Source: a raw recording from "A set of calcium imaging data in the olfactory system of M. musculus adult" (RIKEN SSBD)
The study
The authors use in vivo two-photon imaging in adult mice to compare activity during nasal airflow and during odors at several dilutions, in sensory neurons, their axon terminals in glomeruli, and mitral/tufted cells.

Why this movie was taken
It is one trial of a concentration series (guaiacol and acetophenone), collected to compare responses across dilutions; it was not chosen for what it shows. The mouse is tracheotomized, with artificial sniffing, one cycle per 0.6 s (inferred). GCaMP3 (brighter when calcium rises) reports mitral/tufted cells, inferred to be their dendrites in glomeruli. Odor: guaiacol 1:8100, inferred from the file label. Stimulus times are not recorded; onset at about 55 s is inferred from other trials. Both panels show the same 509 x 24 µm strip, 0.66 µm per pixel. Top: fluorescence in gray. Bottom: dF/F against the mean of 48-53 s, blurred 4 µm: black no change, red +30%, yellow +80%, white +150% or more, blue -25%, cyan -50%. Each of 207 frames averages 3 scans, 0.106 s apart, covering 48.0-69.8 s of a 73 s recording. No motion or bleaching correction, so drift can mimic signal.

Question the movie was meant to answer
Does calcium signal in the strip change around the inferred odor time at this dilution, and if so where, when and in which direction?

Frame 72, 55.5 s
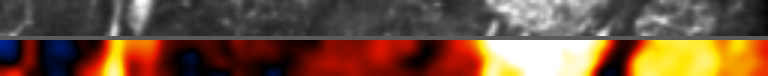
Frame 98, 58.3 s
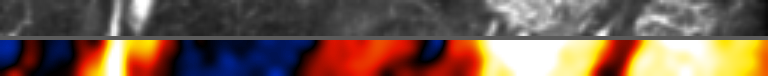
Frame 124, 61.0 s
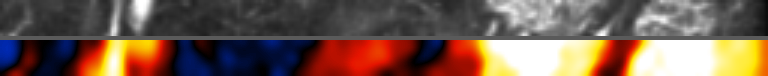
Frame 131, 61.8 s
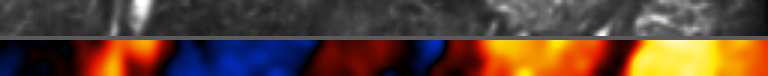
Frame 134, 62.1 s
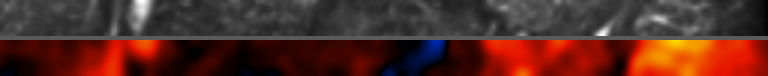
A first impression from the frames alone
Odor removes airflow peaks without deepening the troughs. Seen: before odor this stretch rises and falls with the sniff. From about 56 to 61.8 s it stays flat or slightly below baseline while other domains are strongly active, and by 62.1 s it is back at baseline or above. Measured in the notes: the swing falls from about 7% to 3%, mostly by loss of peaks, and all companion trials repeat it. Inference: this resembles a selective block of phasic airflow input, as presynaptic inhibition of sensory terminals or feedforward inhibition of tufts could produce. A steady downward offset from drift would keep the swing and lower both peaks and troughs.

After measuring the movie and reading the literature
Odor quiets airflow-driven glomerular activity, then it rebounds
In all five trials of one mouse, a stretch of olfactory bulb that pulses with each artificial sniff pulses less during an odor that excites its neighbors, and its brightest fine structures also dim below their usual low point, at least with guaiacol, before it pulses more strongly than before.

Not available: blank air, airflow record, focus series, pharmacology, a second mouse. So cause and mechanism are untested, and everything below concerns one strip in one mouse.

Before odor, this stretch pulses with every artificial sniff, with a raw swing of 17-21%, not the 7% first reported. During odor the swing falls to 6-8% in four guaiacol trials and 10.6% in one acetophenone trial: 5 of 5. Image shifts are at most a quarter pixel, and the signal returns above its start, so neither sideways movement nor bleaching explains it.

The claim that peaks vanish while troughs stay put does not hold for the bright dendritic structures. It holds for the regional mean because averaging mixes opposite changes. In raw, uncorrected pixels the brightest tenth, chosen on separate sniff cycles, falls 7-12% below its pre-odor trough in guaiacol, every odor cycle below every pre-odor cycle in 4 of 4 trials, one narrowly. Acetophenone falls 4% with overlap. The middle pixels do not change and the darkest rise 9-18%. A projection onto fine structure, insensitive to smooth haze, gives lower troughs in 5 of 5.

Could this processing create the fall? The display is smoothed and averages three scans, which mixes neighbors but should not create an odor-timed fall. Defocus could dim bright and brighten dark pixels; a model without blur fits best in 5 of 5, yet strong blur would remove most of the inferred fall. The added light also has a pattern shared across trials (r 0.58-0.77), so it is not purely haze, and a coarser spatial band does not fall. These count against a simple 'suppression plus smooth haze' model, and I hold real trough suppression at about 0.75.

The simplest reading is ordinary odor suppression of tufts that the odor does not excite. Reduced sensory drive and lateral inhibition both fit. The nearest opened paper, PMC5179112, shows that activating other glomeruli lowers mitral/tufted firing at all respiratory phases; PMC8059884 finds suppressive calcium often accompanied by less glutamate. Weaker airflow remains possible (0.15): other regions also lose swing, although the two odors act oppositely on left-domain fine structure. In the acetophenone trial the left domain begins to fall before the excited domain rises, which I cannot explain.

After odor, mean and swing exceed their starting values in 5 of 5 trials until the record ends. Relative swing barely rises, so the pulse mostly grows with the level. This lasting enhancement is what I did not find in the passages read. The probable source (Iwata et al. 2017) could not be read and may plot it.

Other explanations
1) Selective phasic gate. For: in guaiacol swing falls somewhat more than the mean (relative swing 0.3 to about 0.2); the middle 40% of pixels have unchanged troughs. Against: bright-pixel and fine-structure troughs fall. 0.1.
2) Weaker airflow when the odor valve opens. Required test (blank air) not available. For: raw swing also falls in the left domain (5/5) and at 400-450 (4/5, not acetophenone), and no clearly unexcited region was shown to keep its swing. Against: left fine structure rises with guaiacol (4/4) but falls with acetophenone (1/1), excited domains keep swinging, and the target differs between odors. Unchanged sniff frequency does not test flow strength. 0.15 as main cause.
3) Defocus. It too would dim bright and brighten dark pixels. Against: no-blur fit best in 5/5; process at 590-625 has troughs 0.93-0.96 before and 0.88-1.07 during; rapid reversal. No z data. 0.07.
4) Drift or bleaching. Against: reversal above baseline 5/5. <0.02.
5) Residual swing is partly scattered light: phase is close to that of the excited domains (11 vs -7 and 16 deg in Gua8100); fine structure still swings 0.11-0.20. Open.
6) Calcium floor. Against: bright structures fall below the pre-odor trough.
7) Spontaneous or early change. In acetophenone the left domain starts falling at about 54.3 s, before the excited mid domain rises at about 55.0 s. One trial; unexplained.

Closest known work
Nearest opened: PMC5179112: stimulating other glomeruli lowers M/T firing across all respiratory phases; in its model several connected columns abolish respiration-evoked activity. Same: sniff-locked and overall activity fall together. Differs: spikes and light stimulation, not odor; no post-odor enhancement in the passages read.
PMC8059884 (opened): suppressive M/T calcium with glutamate rarely excitatory and often below baseline. Differs: does not single out loss of airflow swing.
PMC6597857 (opened): inhalation-linked suppression with GCaMP6f; cites odor suppression in about a third of cells. Differs: 0.25 Hz inhalation.
PMC11908152 (opened, a check, preprint): odor-suppressed M/T glomeruli in awake mice. Differs: no sniff-phase analysis in passages read.
PMC7335155 (opened): inhibitory responses in OSN terminals and somata.
Not in the open collection, not read: PMC6474342, PMC6596515, PMC2566846.
Left as possibly new: only the lasting post-odor enhancement of mean and swing, in one mouse.

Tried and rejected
Subtracting a scaled copy of the excited domain (0-6%) lowers troughs, but the right fraction is unknown. Two script errors were fixed and rerun. My first draft said responsive neighbors stay below baseline after odor; that is wrong for the excited domains and is withdrawn. Equal fall of the two finest bands was dropped as main evidence against blur because those bands overlap; the blur fit replaces it. Dose dependence untestable: excited domain is +239 to +266% at all four guaiacol dilutions.

